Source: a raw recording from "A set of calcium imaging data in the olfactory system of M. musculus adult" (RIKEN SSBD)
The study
Two-photon GCaMP imaging in living adult mice of olfactory sensory neurons (OSNs) and mitral/tufted cell dendrites under controlled nasal airflow and odor. Across the collection, airflow rate, odor, dilution, and periodic versus continuous airflow are varied.

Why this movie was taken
It is one trial of many in a series on mechanosensory (airflow) responses. It films OSN cell bodies in the olfactory epithelium (site inferred from the folder name 'OE_odor'); the GCaMP variant is not recorded. Artificial sniffing has an inferred cycle of 0.6 s. An odor of unknown identity was probably added; its onset, about 49 s, is an estimate from sampled trials of the series, not a recorded time. Both panels show the same 509 x 24 µm strip, 0.66 µm per pixel. Top: gray fluorescence. Bottom: dF/F against the 42-47 s mean: black no change, red +18%, yellow +48%, white +90% or more (clipped), blue -15%, cyan -30%. There are 282 frames, 0.106 s apart, each a mean of 3 scans, covering 30.0-59.8 s of a 60 s recording. Smoothing limits fine detail; motion and bleaching are uncorrected, and airflow may move the tissue.

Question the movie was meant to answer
Does fluorescence in OSN cell bodies change during artificial sniffing and the probable odor period, and if so, where and when?

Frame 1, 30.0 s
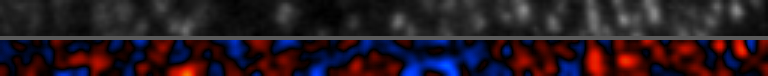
The olfactory sensory neurons here are bipolar cells in the nasal epithelium. Each extends a dendrite to the mucus, where its cilia carry usually one type of odorant receptor, and an axon to the olfactory bulb. In other work, receptor binding activates Golf and adenylyl cyclase III, cAMP opens CNG channels, and calcium entry is amplified by a chloride current. The resulting spikes open voltage-gated calcium channels in the soma, so somatic GCaMP mostly reports firing. Some of these neurons also respond to air pressure, apparently through the same cAMP pathway [PMC7198493], so artificial sniffing alone could excite them before the probable odor arrives.

At this moment the neurons show no coordinated activation. GCaMP outlines scattered round somata of unequal brightness, denser toward one end of the strip, which may reflect differences in indicator level, resting calcium or depth. Relative to the later 42-47 s reference, small rises and falls, mostly under 10%, lie side by side, often extending beyond single somata, with one stronger spot of about 30% at the strip's edge. This patchwork is what photon noise and slight tissue displacement would give; spontaneous firing in a few cells could contribute, but one frame cannot separate them.

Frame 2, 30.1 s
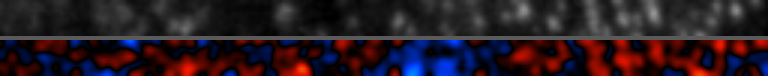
The sensory neurons still show no coordinated activation. Over this 0.1 s the same somata stay in place at nearly the same brightness, while about a fifth of the clearer small rises and falls swap sign and others fade. Somatic calcium is usually cleared, and GCaMP releases it, over a few hundred milliseconds or more, so drops this quick fit photon noise or slight tissue movement better than the end of a spike burst. The stronger spot at the strip's edge has already weakened by about half, which makes spontaneous firing a less likely explanation for it.

Two broader differences persist: a mid-strip stretch of moderately bright somata stays about 5% below the later reference, and the crowded end sits about 4% above it. Because each covers many cells, a small shift in tissue position or focus since the reference, or bleaching at the crowded end, could explain them. Slightly higher resting calcium there is possible, but two frames span only about a sixth of the inferred sniff cycle, so airflow-locked firing cannot be tested yet.

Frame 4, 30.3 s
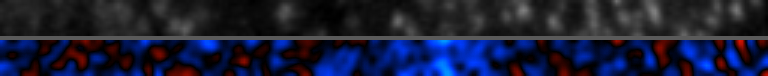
The sensory neurons dim together along nearly the whole strip, and this is not clearly a synchronized fall in firing. Their somata keep their positions. Most of the shift comes in the last 0.1 s, when a mix of small rises and falls becomes mostly values below reference, in the dim stretches between cells as well as over them. The loss is not equal: the brightest somata fall by about 15% in 0.2 s and the dim tissue by about 9%. A fall in calcium confined to somata would leave the dim tissue unchanged, unless that glow comes from out-of-focus neurons. A small focus change as the epithelium moves, perhaps pushed by airflow, would dim sharply focused somata most and fits well; a fluctuation in excitation or detection is also possible. Half an inferred sniff cycle has passed, so only repetition at 0.6 s could link the dip to airflow.

The excess at the crowded end has largely vanished, so bleaching or higher resting calcium there now looks unlikely as its main cause. The mid-strip deficit persists and widens, consistent with a slower offset in tissue position or focus, with the shared dip added to it.

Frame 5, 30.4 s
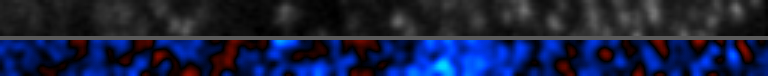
The sensory neurons still show no selective activation. The shared dip lasts into a second frame, which makes a one-frame flicker in excitation or detection less likely. It deepens along the strip, reaching about 13% below reference on average at mid-strip, where it adds to the earlier deficit, and about 4% below at the crowded end. The deficit covers the dim tissue between neurons as well as the somata, and the bright somata lose the most, about a fifth of their brightness since 30.1 s against about a tenth for the dim tissue. They keep their places.

A slight tilt or focus shift of the epithelium would explain this, because a sharply focused soma loses more light than diffuse glow when it leaves the focal plane. Calcium clearing after an earlier airflow-driven rise, blurred into the surroundings by out-of-focus cells, would also dim somata more and remains possible. About two-thirds of an inferred sniff cycle has passed, so a recovery and repeat near 0.6 s would be needed to tie the dip to airflow, and even then movement could mimic firing.

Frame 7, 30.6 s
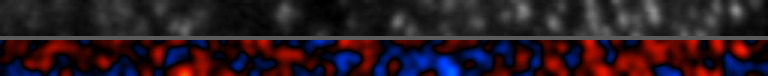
The sensory neurons brighten again together, ending the shared dip about 0.2 s after its deepest point. The recovery starts at the crowded end and mid-strip, then spreads along most of the strip, which now sits mostly slightly above reference. The mid-strip deficit shrinks but remains, as expected if it is a slower offset beneath a passing fluctuation.

GCaMP can rise this quickly after spikes, so speed alone does not exclude firing. The brightest somata regain about 20% and the dim tissue between them about 12%, and no cell stands out with a clear transient of its own. Tissue returning toward its earlier focus probably explains this, although weak activation of many neurons, blurred together, would also be strongest over somata.

One inferred sniff cycle has now passed. The crowded end is again mostly above reference and the spot at the strip's edge has brightened again, as at the start. That hints at an airflow-locked rhythm, but a single return cannot establish one, or separate airflow-driven firing from airflow-driven movement.

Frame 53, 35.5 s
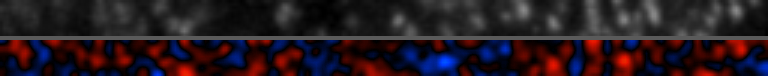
The sensory neurons keep the same baseline over about eight inferred sniff cycles. Their somata hold their places and relative brightness, the crowded end stays mostly slightly above reference, and the mid-strip deficit remains. This argues against a large progressive calcium build-up or strong bleaching so far.

The shared dip has returned: fluorescence falls over about 0.2 s, stays low along nearly the whole strip, then rebounds in about 0.1 s, just before this frame. Its timing fits the 0.6 s cycle, so airflow locking is now more likely than a chance fluctuation.

A fast rise and slower fall could reflect a brief calcium entry each sniff followed by clearance, and some gains sit on bright somata at the crowded end. However, the dim tissue between cells changes too, so airflow probably shifts the epithelium through focus. Weak sniff-driven firing may add to this but cannot be separated here.

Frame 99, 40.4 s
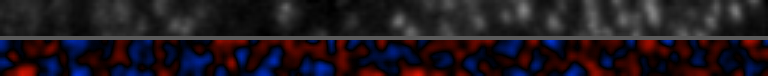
The sensory neurons keep a steady baseline through about eight more inferred sniff cycles, and no soma has become lastingly brighter before the probable odor. The mid-strip deficit has faded into a mixture of small rises and falls. This suggests slow settling of tissue position or focus rather than a calcium change, although approaching the 42-47 s reference would shrink any slow drift.

The shared dip recurs: in the last full cycle fluorescence drops within 0.1 s, stays low for about 0.2 s, rebounds in 0.1 s, and then eases back to mixed. Rebounds near 30.6, 35.4 and 40.2 s fit multiples of 0.6 s, strengthening the case for airflow locking. The abrupt drop and flat trough, shared by cells and the dim tissue between them, resemble tissue being pushed and released more than GCaMP clearance. Somata still change more than that tissue, about 18% against 10% at the latest rebound. One elongated structure at the crowded end is among those that gain most just after rebounds, so weak sniff-driven firing there remains possible, but movement could also produce it.

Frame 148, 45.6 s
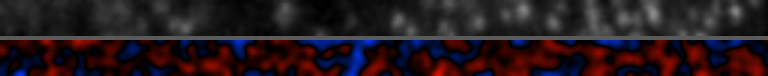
The sensory neurons end this interval at the same baseline, about 3 s before the probable odor, with the same somata in place at similar brightness and none lastingly brighter. Closeness to zero is partly built in, because this moment falls inside the reference window.

The airflow-locked rhythm persists: the rebound here comes about nine 0.6 s cycles after the one near 40.2 s. In this cycle fluorescence stays mostly above reference for about 0.3 s, falls below it at 45.3 s, deepens until 45.5 s, then recovers within 0.1 s. The trough is therefore not flat in every cycle.

A fast rise and more gradual fall, about equally deep at mid-strip and the crowded end and shallower toward the sparse end, makes brief calcium entry each sniff followed by clearance somewhat more plausible. However, dim tissue between somata still changes with them, so airflow-driven focus shifts, or a mixture of movement and weak firing, remain possible.

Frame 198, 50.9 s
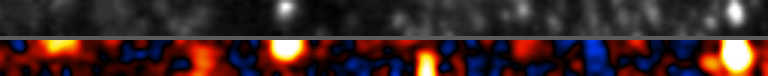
A small subset of sensory neurons takes on a large somatic calcium load, probably because odor has bound their receptors and driven sustained firing. The rise begins at 48.4-48.6 s, slightly before the estimated 49 s odor start, and appears within about a tenth of a second in a moderate mid-strip soma, a bright soma at the crowded end, a dim patch at the strip's edge between them, and the crowded-end soma's neighbor. Such agreement points to one shared stimulus. The crowded-end soma climbs in jumps at about 48.5, 49.2 and 49.8 s, one per sniff cycle, and the edge patch does the same, as if each sniff brought a further pulse of odor. By 50.9 s both main somata have roughly tripled or more in raw fluorescence.

Other sites gain less, including a partial profile at the sparse end, and most neurons stay near baseline. This sparse pattern fits one receptor type per neuron, with weaker gains reflecting lower sensitivity, partial focus or spillover from bright neighbors. A focus shift should not single out these cells so strongly, and the gains persist through whole 0.6 s cycles. The neighbor of the crowded-end soma already fades, from about 49.2 s, while the two main somata are still rising.

The small strip-wide rhythm continues, and its rebounds coincide with the jumps, so it adds to them; the jumps are much larger. A narrow column at the crowded end falls below reference for part of the cycle; movement is likelier than odor suppression.

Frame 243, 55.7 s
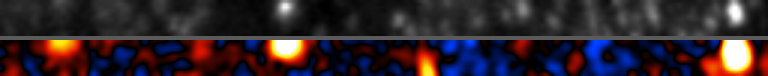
The same few sensory neurons still hold a large calcium load, probably because odor brought in by repeated sniffs keeps them firing, but none is still gaining. The two strongest somata peak in raw fluorescence near 51-52 s, at about 2.6 and at least 2.8 times baseline above it, and by 55-56 s the gain has eased to about 2.2 and 2.6. No new responder has appeared since about 51 s, so the response stays sparse and selective.

The weaker responders decline sooner or further. The patch at the strip's edge and the partial profile at the sparse end also peak near 51-52 s, then lose roughly half and a third of their gain, and the neighbor of the crowded-end soma has less than half of its early peak. Receptor adaptation could do this: in other work, calcium-calmodulin feedback on the CNG channel weakens the response to lasting cAMP [PMC7198493]. Displacement of a partly visible cell could add to the loss at the edges, but the neighbor lies inside the strip and fades too. A falling odor concentration would give a similar result.

The airflow rhythm continues underneath, peaking near 55.2 s, 25 cycles after the 40.2 s rebound. The crowded end and its narrow column fall below reference again in the trough but recover near the peak, which still favors movement over steady odor suppression, perhaps with slight bleaching.

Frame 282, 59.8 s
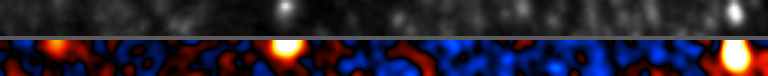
The two strongest sensory neurons still carry a large calcium load about 11 s after their rise began, probably because odor continues to drive them, although slow clearance could prolong the signal if odor delivery has stopped. Both somata stay largely clipped in dF/F through a whole cycle, but their raw fluorescence keeps easing: the mid-strip one has lost nearly 30% of its peak gain and the crowded-end one at least 15-20%. No new strong responder appears.

The weaker responders fade further: the edge patch between those somata keeps only about a quarter of its peak gain, and the partial profile at the sparse end a little under half. Two responders that lie within the strip, the crowded-end soma's neighbor and one toward the sparse end, also keep only about a third or less. Slight displacement at the strip's edge therefore cannot explain all of the fading; receptor adaptation or falling odor explains it better.

The airflow rhythm persists. Tissue brightens within 0.1 s at 59.4 s, seven cycles after the 55.2 s peak, then drops between 59.6 and 59.7 s. Cells and intervening tissue still change together, so movement probably contributes much of it, while weak sniff-driven firing remains unresolved. The sustained, cell-selective gains are the clearest neural response here.

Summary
Olfactory sensory neurons fire when odorants, and in some cells airflow pressure, drive their ciliary cAMP pathway. Spikes then admit calcium to the soma, where GCaMP reports it. From 30.0 s to about 48.4 s the neurons held a steady baseline, crossed by a small fluctuation with a period of 0.60 s, the inferred sniff cycle. Somata and the dim tissue between them changed together, but bright somata changed up to about twice as much (roughly 15-20% against 10% from trough to rebound). Focus movement or weak firing could each give that pattern. A mid-strip deficit faded by about 40-41 s and was absent from the companion trial of the same field, so tissue settling is likelier than a calcium change.

At 48.4-48.6 s a mid-strip soma, a crowded-end soma, a patch at the strip's edge and a neighboring soma began to rise almost together. The two main somata climbed to about 2.6 and at least 2.8 times baseline above it by 51-52 s. A few other sites gained less, and most neurons stayed near baseline. All responders then declined: the two main somata lost about 15-30% of their gain by 59.8 s, the weaker ones about half to three-quarters.

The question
The movie answers this partly. For the probable odor period the answer is clear: a sparse set of neurons rose from about 48.5 s, near but slightly before the estimated 49 s, peaked mostly at 51-52 s and remained raised to the end. The companion trial shows the same cells, the same onset to within about a tenth of a second and similar declines, so the response is reproducible. Its timing and cell selectivity favor odor, though there is no odor record or odor-free control.

For artificial sniffing alone, fluorescence fluctuates along nearly the whole strip in time with the cycle (30.3-30.6, 35.5, 40.4 and 45.6 s). Because intervening tissue shares the change, movement and weak mechanosensory firing cannot be separated.

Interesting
1. The crowded-end soma loads calcium in jumps at about 48.5, 49.2 and 49.8 s, one per sniff cycle. The edge patch does the same, and both repeat it in the companion trial. Each sniff probably delivers a further pulse of odor. The jumps coincide with the rebound of the strip-wide rhythm but are much larger, so movement alone should not make them. Confidence is moderate; shifted sniff phase and continuous airflow would test it.

2. Responders differ in persistence. The neighbor of the crowded-end soma peaks near 49.2 s and fades while that soma is still rising, and weak responders inside the strip fade as well as those at its edge. Cells may differ in sensitivity or adaptation, and falling odor could contribute. Confidence is high for the fading, which the companion trial repeats, and low for the cause. Motion-corrected traces across dilutions and longer odor steps would help.

3. The depth of the sniff-locked fluctuation differs between somata, from about 4% to 10% either side of the mean before odor, and the same somata are shallow or deep in both trials. This could mark mechanosensitive cells or simply each cell's position relative to the focal plane. Confidence in a neural cause is low; a calcium-insensitive marker would distinguish them.

4. Parts of the crowded half fall below reference late in the response. The narrow column was already declining slowly before the odor, in both trials, so bleaching or drift is likelier than odor inhibition there. In other work, inhibition was harder to detect in these cell bodies than in glomeruli [PMC7335155]. Confidence in suppression is low; odor-free trials would help.

